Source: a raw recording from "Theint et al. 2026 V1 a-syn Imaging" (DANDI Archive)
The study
Lewy body dementias involve alpha-synuclein aggregates in cortical neurons and impaired visual perception. Thy1-jRGECO1a mice received alpha-synuclein pre-formed fibrils, which seed aggregates, or a control solution in primary visual cortex (V1), and were imaged awake through a cranial window over the following months.

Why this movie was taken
It is one of many recordings of spontaneous and visually evoked activity. Mouse 307, awake and head-fixed, 5 months after injection; the file does not say which injection. Two-photon imaging of V1 upper layers, 200 µm deep. jRGECO1a brightens when neurons and their processes fire; it does not report aggregates. Left: fluorescence, fixed contrast. Right: same field, dF/F above each pixel's 30th percentile, 0% (black) to +60% (white); faint flickering grain is photon noise. By protocol, gratings in one of 8 directions were shown to the opposite eye for 1 s, with 3 s of gray between; onsets and directions are not in the file. The clip, 0 to 59.6 s, is 600 of 1500 raw frames (10 Hz), 4 averaged per frame (0.4 s), aligned and smoothed; motion in depth and bleaching are uncorrected. Pixels 1.1 µm. The view may be rotated or mirrored. The clip was not chosen for its content and may be uneventful.

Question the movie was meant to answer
What activity, if any, do V1 neurons and their processes show during grating presentation, where and when?

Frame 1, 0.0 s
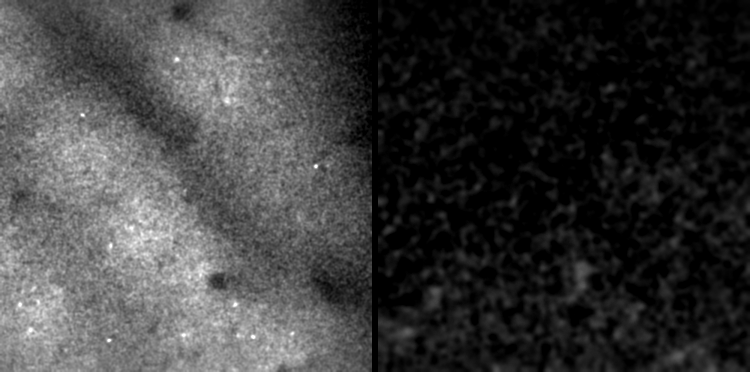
This is layer 2/3 of an awake mouse's visual cortex, where excitatory neurons expressing jRGECO1a sit in a dense felt of dendrites and axons, the neuropil. When a neuron spikes, voltage-gated channels admit calcium, which binds the indicator and brightens it within tens of milliseconds. In V1 neurons of anaesthetized Thy1-jRGECO1a mice the signal then falls by half in only about 0.11 to 0.18 s (PMC6181368), less than one 0.4 s frame here. In mouse V1, each grating normally recruits a sparse set of cells tuned to its direction, and the neuropil carries the summed activity of many local and long-range inputs. The recording asks whether that pattern appears here, five months after an injection of either fibrils or control solution.

Neuropil supplies most of the resting fluorescence, and few cell bodies stand out from it. The broad dark diagonal band is probably the shadow of a pial vessel above, and the small dark discs are probably vessels descending through the plane. The tiny steady bright points are too small for somata; they may be indicator stored in lysosomes, known in these lines (PMC6181368), or lipofuscin, and cannot be read as aggregates.

The network is near its baseline now: dF/F is mostly noise, with only a few weak, soma-sized or more diffuse patches on one side of the vessel band, perhaps low-level or decaying activity. Nothing indicates whether a grating is on.

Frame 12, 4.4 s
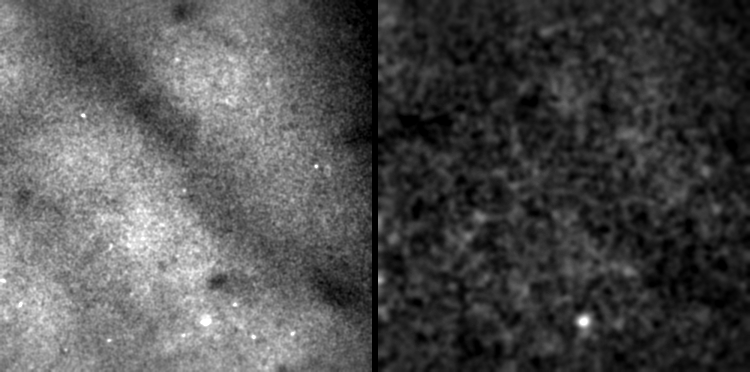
Single neurons are firing one after another, and the wider neuropil rises twice. In the corner on the near side of the vessel band, a soma-sized source about 14 µm across brightens by 0.4 s, stays bright to 2.0 s and is gone by 2.4 s. With an indicator that falls by half within about 0.2 s, such a plateau needs repeated spiking, or a body held briefly in focus. Meanwhile a short, weak rise of about 7% crosses the whole neuropil at 1.2 s and is over by 2.0 s. A weaker elongated patch across the band, probably part of a soma or a dendrite, peaks at 2.4 s and fades by 3.2 s.

From 4.0 s a second, larger rise spreads across the field, and at 4.4 s another round, soma-sized source reaches the top of the dF/F range. Shared input to many fine processes could produce that spread, whether from a grating or from arousal or movement. A small depth shift could also contribute: some of the points I called steady fade or appear, so not all are fixed deposits. Without stimulus times, none of these events can be called visually evoked.

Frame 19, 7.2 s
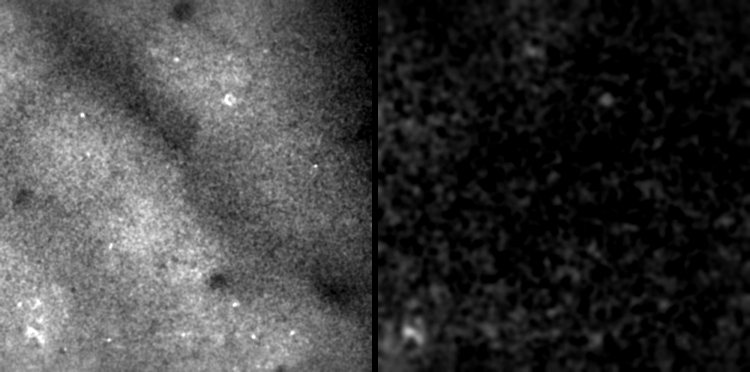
The neuropil now completes a broad rise and fall, while different compact sources brighten at different times. The rise builds to about 15% at 5.2 s, strongest in a patch beyond the vessel band, is still 10% at 6.0 s, has largely subsided by 6.4 s and is near baseline at 7.2 s. Synchronous input to many dendrites and axons would produce this wave. It lasts more than 2 s, longer than a 1 s grating plus this indicator's fast decay would give, so either the circuit stays active after the stimulus or arousal contributes.

The source bright at 4.4 s fades by 5.2 s. Another, in the far corner on the near side of the band, peaks at 5.6 s, and a third flares at 6.8 s as the neuropil falls, so these sources do not simply follow the population.

At 7.2 s that third source has become an irregular cluster, and a ring, probably a soma with indicator excluded from its nucleus, is sharp despite weak dF/F. Both suggest a depth shift, which may also contribute to the field-wide dimming and to some of the flares.

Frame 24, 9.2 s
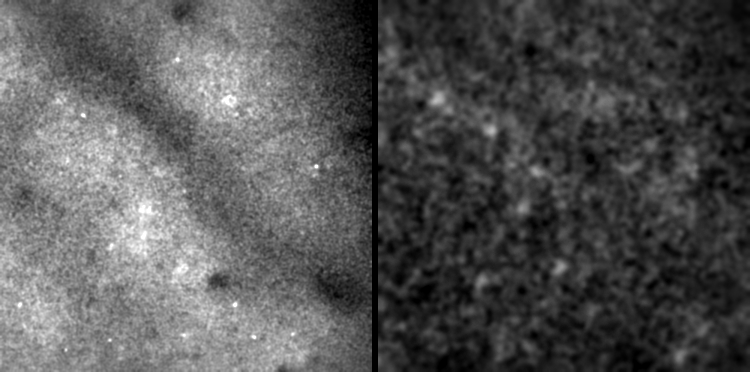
The network switches from quiet to a shared rise in activity, and this time several neurons join together. Calcium signal sinks across the whole field to below baseline at 8.4 s, then the neuropil brightens by 8.8 s and further at 9.2 s. About half a dozen roughly soma-sized sources emerge from it, most along the near border of the vessel band. Common input arriving on many dendrites and driving a few local cells to spike would look like this.

The rise begins roughly 4 s after the previous one, which matches the grating cycle and makes a visual response more plausible, but two cycles are not proof and arousal remains possible.

Depth shift is also likely: the ringed soma blurs away by 8.4 s and is sharp again at 9.2 s, so refocusing may inflate the rebound. The corner cluster fades without returning, so whether it reflected firing or tissue passing through the plane is unresolved.

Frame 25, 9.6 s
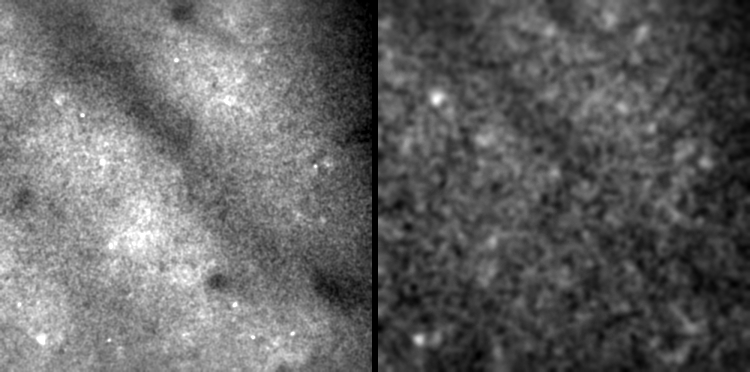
The shared rise is still building, but it is now carried more by the neuropil than by the cells that opened it. Calcium signal climbs across the fine processes on both sides of the vessel band, by about 20 to 25% in the half of the field around the band's upper stretch and by 12 to 14% toward the opposite edge. Summed synaptic and axonal input that is uneven across the cortex would produce this gradient.

Individual cells diverge. One soma-sized source near the band strengthens from its weak start at 9.2 s, as expected if spikes keep adding calcium faster than it is cleared. A compact source in the far near-side corner appears within one frame. Most of the others along the near border fade into the raised neuropil within 0.4 s, which fits fast jRGECO1a decay after a burst.

The ringed soma also loses sharpness, so tissue may be shifting in depth as well, and some of those brief sources could instead have just crossed the plane.

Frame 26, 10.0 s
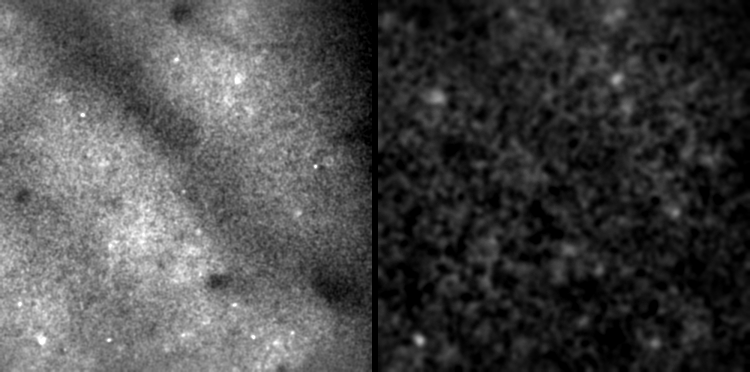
The shared rise ends almost at once: neuropil calcium signal drops from about 18% to 7% across the whole field within 0.4 s, so 9.6 s was the crest of this wave. Synaptic and axonal drive probably fell together. In other Thy1-jRGECO1a mice the indicator loses half its signal in under 0.2 s (PMC6181368), so clearance can follow such a stop without help from tissue movement. The crest comes about 4 s after the last one, and a wave of little more than 1 s suits a 1 s grating with a fast indicator, although arousal could do the same.

The soma-sized source near the band outlasts the neuropil but dims by about half, as calcium clearance after a burst would predict. The corner source persists, yet it sits on a bright compact point, so refocusing could explain it as well as firing. Across the band, a new compact source appears beside the former ring's position as the population falls; it may be a neuron firing or another structure entering the plane.

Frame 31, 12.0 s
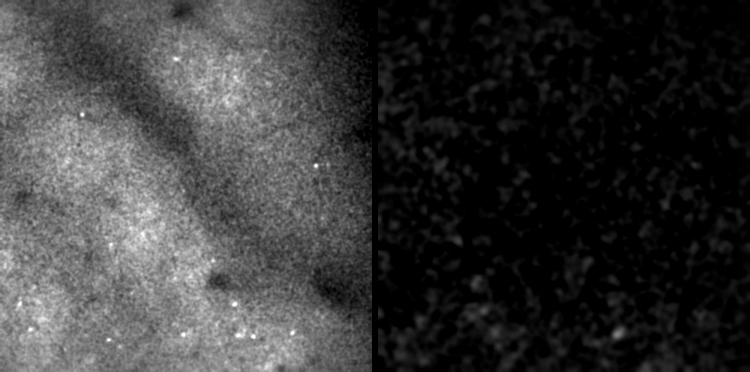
The network has gone quiet, and one local source carries most of the remaining signal. A compact structure across the vessel band, already weakly bright at 10.0 s, peaks at 10.4 s after the neuropil has fallen, then fades until it is gone at 12.0 s. A fade over more than a second is slower than indicator decay alone, so one neuron or thick dendrite may have kept spiking at a falling rate. However, it turns from round to elongated by 11.2 s, so movement in depth may have altered what was sampled.

The corner source and the soma-sized source near the band have both vanished by 10.4 s, as fast clearance allows. Another compact source on the near side emerges at 11.2 s and persists, but it coincides with a newly sharp bright point, so refocusing is as likely as firing.

The neuropil holds a low plateau of about 2 to 4% until 11.6 s and slips back to baseline at 12.0 s. Quiet here is compatible with a gray interval without establishing one.

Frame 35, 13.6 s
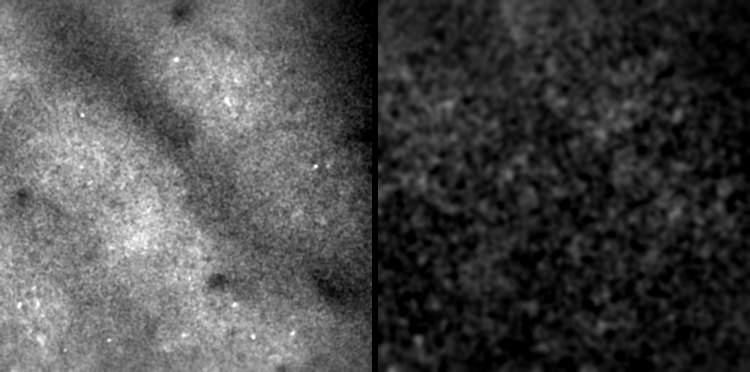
The neuropil begins a third shared rise, this time with almost no individual neurons standing out. Calcium signal bottoms out across the field at 12.4 s, then climbs over three frames to 13.6 s. It is again strongest around the upper stretch of the vessel band, as at 9.6 s. Input arriving on many fine dendrites and axons would produce this, while few local cells fire enough to show; a grating direction they do not prefer is one possible reason.

The shared rises begin near 4.4, 8.8 and now 12.8 s, close to the 4 s stimulus cycle. That strengthens the case for a visual response, though recurring arousal or movement is not excluded.

Depth shifts still contribute: the near-side source left at 12.0 s vanishes by 12.4 s together with its bright point, which favours refocusing over firing. Another near-side source appears only at 13.2 s and is equally ambiguous, while bright points beyond the band sharpen as the neuropil recovers.

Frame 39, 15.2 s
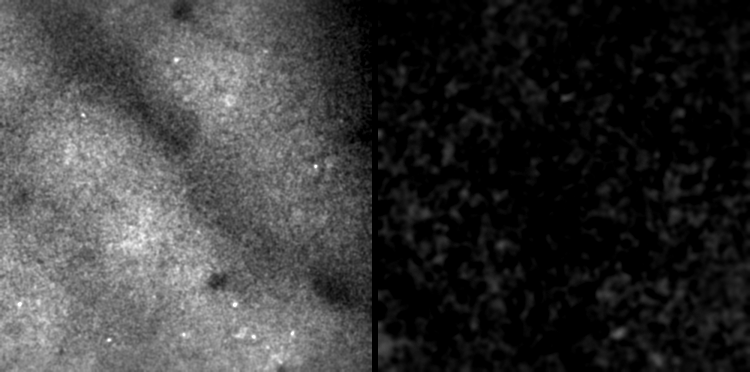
The third shared rise runs its course, and this time the neuropil subsides gradually before falling away. Calcium signal crests near 9% at 14.0 s, about 4.4 s after the last crest, stays strongest around the upper vessel band, and eases through 14.4 and 14.8 s. That is slower than the indicator's own decay, so input to the fine processes probably tapers rather than stopping at once. Lasting about 2 s, this wave would suit a grating response with some activity after it, although arousal still fits.

Few neurons join. Two weak compact sources appear around the crest. At 14.8 s, two brighter ones stand out as the neuropil declines. The one across the band is round and soma-sized beside a largely unchanged bright point, so a spike burst is plausible; the near-side corner one sits among shifting points and is ambiguous.

By 15.2 s both have gone and the neuropil is back at baseline. Fast clearance could do this in one frame, but corner points fade and others sharpen at the same time, so a small depth shift may add to it.

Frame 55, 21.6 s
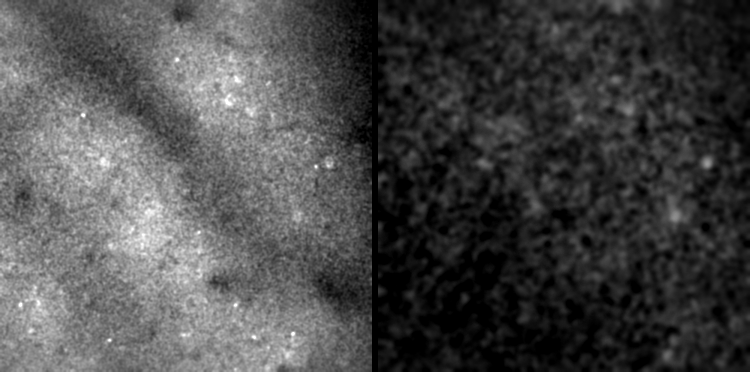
The network stays quiet for about 6 s, then a fourth shared rise begins. Where a 4 s rhythm predicts a crest, near 18 s, the neuropil gives only a faint bump of about 3% at 18.0 s and another of 5% at 19.2 s, mostly on the near side. One cycle is therefore nearly skipped. A grating direction that drives this patch weakly, or a change in arousal, could explain that; so could earlier waves not being visually locked. The new rise does fall near the next expected time.

In the near-side corner, one compact source is bright at 17.2 s and again from 18.8 to 19.6 s, with a neighbouring ring at 20.4 s, but bright points sharpen and fade there too, so firing is uncertain.

After a low at 20.4 to 20.8 s, the neuropil is raised by 21.6 s, most across the band and along its upper stretch, least on the lower near side. Two soma-sized sources across the band brighten, perhaps active neurons. However, several somata also sharpen on both sides of the band, so refocusing may inflate the rise.

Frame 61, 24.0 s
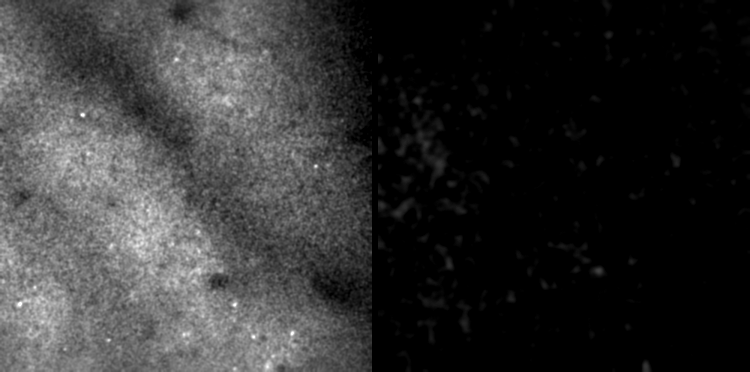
The fourth shared rise has two peaks and then drains away, leaving the network at another field-wide low. Neuropil calcium crests near 9% at 22.0 s, strongest along the near border of the vessel band, drops to 3% at 22.4 s, rebounds to 9% at 22.8 s, then falls until it is about 5% below baseline at 24.0 s. Two bouts of shared input would fit, since jRGECO1a in this kind of mouse decays fast enough to show a dip of one frame. A last weak residue lies at the near-side edge far from the band.

The two soma-sized sources across the band vanish by 22.4 s along with the resting outlines of their somata, so refocusing explains them at least as well as firing. A near-side corner source lasts one frame on a brightening point, with the same ambiguity.

Two small sources appear beside a descending vessel at 22.8 s. One weakens by 23.6 s, as after brief firing. The other, at the vessel's edge, keeps its contrast while the neuropil around it falls, which suggests a shifting vessel edge rather than spiking.

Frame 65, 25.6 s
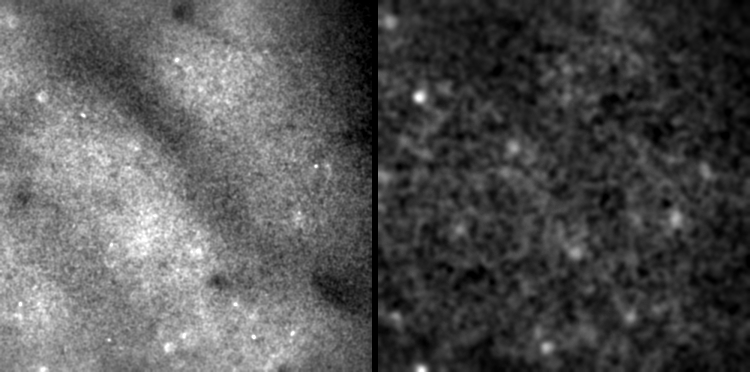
After the deepest field-wide low of the recording so far, the network begins a fifth shared rise, now with many compact sources joining in. Neuropil calcium signal bottoms out about 12% below baseline at 24.8 s, recovers broadly to 4% at 25.2 s and reaches about 11% at 25.6 s, roughly 4 s after the previous rise, so the stimulus rhythm regains support despite the nearly skipped cycle. This rise is more even across the field than earlier ones. Common input to many dendrites, driving some local neurons to spike, would produce it; arousal remains possible.

By 25.6 s about ten sources stand out on both sides of the vessel band, the strongest a round, soma-sized one near its upper stretch. Several somata sharpen while some bright points dim, however, so depth shift probably adds to both the sources and the rise. One site by the near border flares at 24.4 s while the field is low, weakens sharply by 24.8 s and returns. Brief bursts could do this, but so could a body moving in and out of the plane.

The source beside the descending vessel persists through the low until 24.8 s, making a shifting vessel edge more likely than firing.

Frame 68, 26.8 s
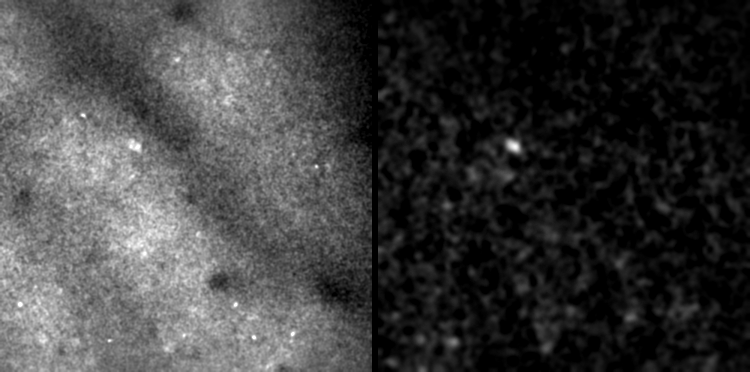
The fifth shared rise holds and then ends: neuropil calcium stays at about 9 to 11% through 26.0 and 26.4 s, then drops to near baseline, about 2%, by 26.8 s. Some 1.5 s of common input to dendrites and axons would fit a grating response, and the end is no faster than jRGECO1a can decay in these mice, so it may simply mark when the drive stops.

The compact sources drop out at different times. The strongest one, near the band's upper stretch, dims at 26.0 s, is weak at 26.4 s and gone by 26.8 s, compatible with calcium clearance after a burst, although its resting outline fades too. A source across the band peaks at 26.4 s and is nearly gone one frame later.

One structure by the near border runs against the population, strengthening at 26.0 s, weakening at 26.4 s and becoming the brightest source at 26.8 s. A neuron firing twice could do this, but it changes from a round, soma-like body to a tight pair of bright points, which favours different structures crossing the plane over repeated spiking.

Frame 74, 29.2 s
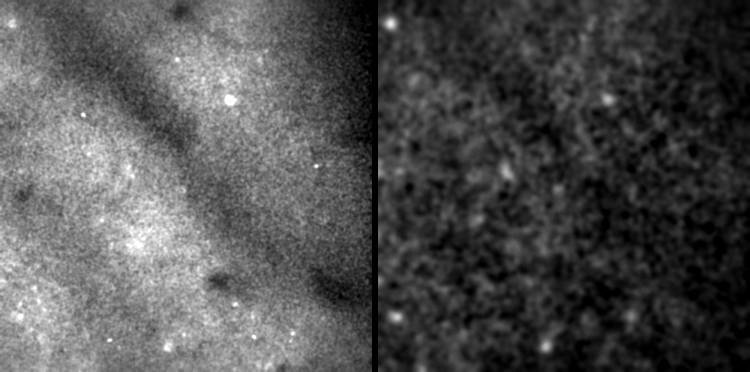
The network recovers from a shallow low, with several local sources joining a modest shared rise. Neuropil calcium signal dips about 3% below baseline at 27.2 s, returns to 6 to 7% by 28.0 s and reaches 10% by 29.2 s, now mostly around the band's upper stretch on the near side. Returning input to dendrites and axons would do this. It starts more than a second before the 4 s rhythm predicts, so either part of it is not stimulus-driven or a depth shift adds to it.

The best candidate for firing is a round, soma-sized source beside the band's upper end: it appears at 28.4 s, peaks at 28.8 s and dims by 29.2 s. That is slower than the indicator's decay, so spiking probably tails off rather than stopping. Another, at the near-side edge, stays bright from 27.6 s onward.

The near-border structure fades and returns repeatedly, alternating in strength with a neighbour, supporting movement through the plane. Across the band, a body becomes very bright at 29.2 s with only modest dF/F, so its resting signal is often high and refocusing is likely.

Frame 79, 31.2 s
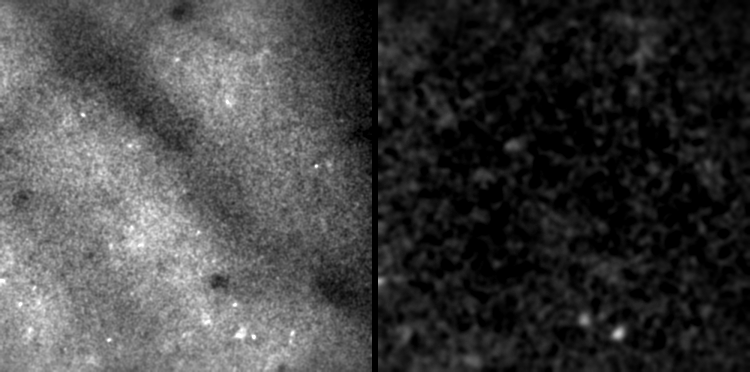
The neuropil completes a sixth shared rise, one of the stronger ones, then drains away over more than a second. After dipping to 6% at 29.6 s, calcium signal crests at about 12% at 30.0 s, roughly 4 s after the fifth rise. It is strongest on the near side of the vessel band, with about half as much at the far edge across it, and eases through 8% at 30.4 s and 5% at 30.8 s to about 4% at 31.2 s. Synchronous input to dendrites and axons that tapers off, driving few local cells, would fit a grating response, though arousal or depth movement could still contribute.

The round source beside the band's upper end keeps fading and is nearly gone by 30.4 s, supporting spiking that died away.

Two compact sources past the descending vessel on the near side outlast the neuropil. One stays at about the same contrast from 30.0 to 31.2 s, so continued firing or a body resting in focus is possible. Its neighbour appears at 30.0 s, fades, then returns brighter at 31.2 s as its resting structure sharpens, which favours refocusing.

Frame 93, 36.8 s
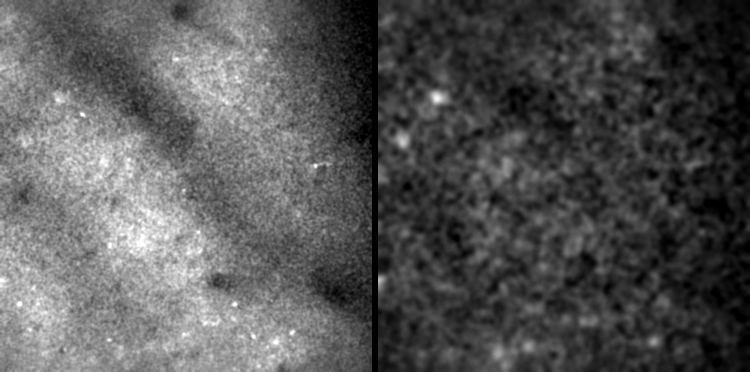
The neuropil completes a weak seventh shared rise, then begins a stronger eighth. Calcium signal dips about 4% below baseline at 32.0 s and recovers first across the vessel band, where it reaches 8 to 10% at 32.8 s while the upper near side stays flat. A broad, gentle plateau of about 6% follows from 33.6 to 34.4 s, about 4 s after the last crest. The field is back at baseline by 36.0 s and climbs to 9% at 36.4 s and 12% at 36.8 s, slightly early for that cycle. Grating-driven input of varying strength fits, but arousal does too.

The brightest local event comes in that quiet spell: the near-border site flares at 32.4 and 32.8 s, then fades. A burst of spikes is possible, though this site has repeatedly come and gone, so refocusing is too.

At 36.8 s two soma-sized sources stand out on the near side, by the band's upper stretch. One lies beside a bright point that barely changes, so spiking is plausible, although its soma was not visible at 36.0 s. Both sources past the descending vessel have faded by 32.0 s with their resting structures, so refocusing suits them better.

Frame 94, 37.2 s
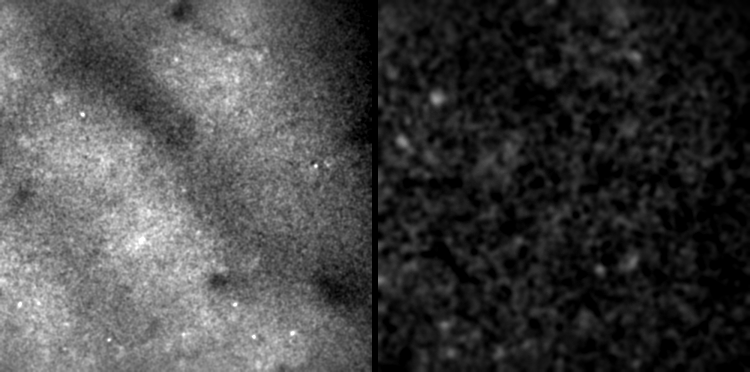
The eighth shared rise falls by more than half within 0.4 s: neuropil calcium signal drops from about 12% to 5%, leaving a modest remnant over much of the field. Shared input has probably weakened abruptly, and jRGECO1a in these mice clears fast enough to show it. The thin process across the band also breaks up and several corner points fade, so some movement in depth may accompany the fall.

The two soma-sized sources by the band's upper stretch remain, dimmer but in place, and they lose less of their contrast than the neuropil does. The stronger one keeps a faint resting outline while the neuropil drops, so a neuron that is still spiking at a lower rate is somewhat more plausible, though partial defocus could also dim it.

Two weak compact sources appear beside the descending vessel. Given the earlier ambiguity there, a shifting vessel edge is as likely as firing.

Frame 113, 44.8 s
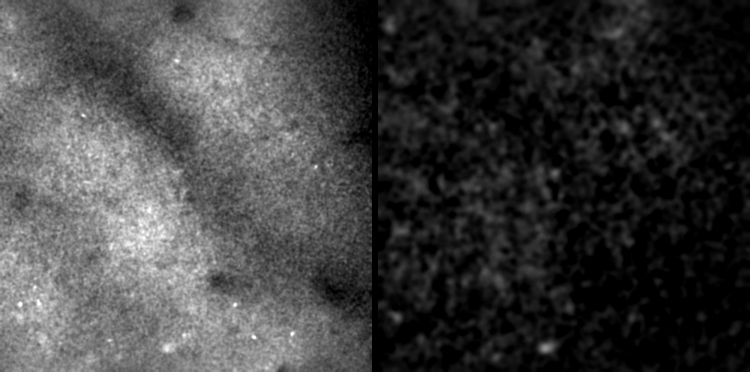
The neuropil now swings up and down several times, with two strong shared rises where the 4 s rhythm expects one. After a bout of about 6% at 38.4 s, calcium signal falls below baseline by 40.0 s, then rises to 9% at 41.6 s, close to the expected crest. It collapses to 8% below baseline at 42.4 s, rebounds to about 10% at 42.8 to 43.2 s and is low again at 44.0 s. Grating-driven input could give the first of these; the second may be a further bout of shared input, arousal or refocusing.

The two sources by the band's upper stretch fade over about a second and are gone by 38.4 s, while the neuropil is up, which fits spiking that dies away. In the near-side corner a soma-sized source is bright at 41.6 and 42.0 s and gone by 42.8 s, so a burst is plausible.

Across the band, a ringed soma is conspicuous from 39.6 to 41.2 s, dims at 41.6 s, returns during the 42.4 s low and is lost from 42.8 s. Its changing visibility suggests that depth shifts accompany some swings. The near-side source at 44.8 s coincides with a newly visible soma-like body, so firing and refocusing are both possible.

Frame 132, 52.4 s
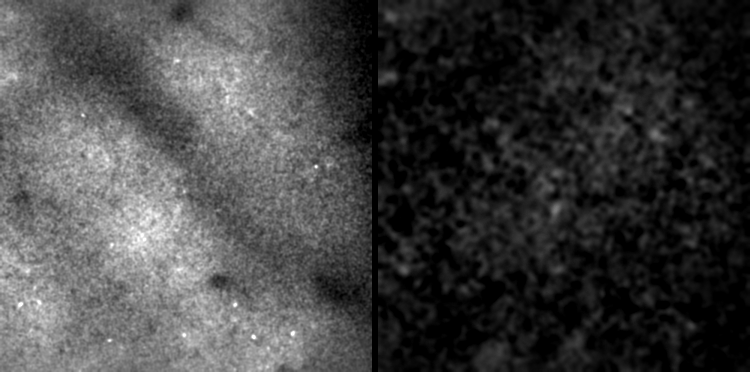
The neuropil goes through an uneven shared rise between low periods, then starts recovering again. Its modest signal of about 3 to 4% persists to 46.4 s, sinks below baseline from 47.2 s, jumps to 7% at 48.8 s, drops 6% below baseline at 49.2 s and returns to 7% at 50.0 s on both sides of the vessel band, strongest at mid-field. Two short bouts of common input to dendrites and axons would fit, the second close to the expected 4 s cycle. So rapid a reversal across the whole field could also include movement in depth. Another low at 52.0 s gives way to a modest recovery at 52.4 s, near the next expected onset.

One compact site on the band's near border is weak at 44.8 s, bright at 46.0 s, lost by 46.8 s and bright again for one frame at 50.4 s. A neuron or dendrite firing intermittently could do this, but so could a structure moving in and out of focus.

The near-side source present at 44.8 s disappears with its body by 46.0 s, favouring refocusing. A soma-sized corner source is bright at 46.0 s and again, strongly, at 50.8 s just after the neuropil falls, fading over about a second; a burst or a body crossing the plane would both fit.

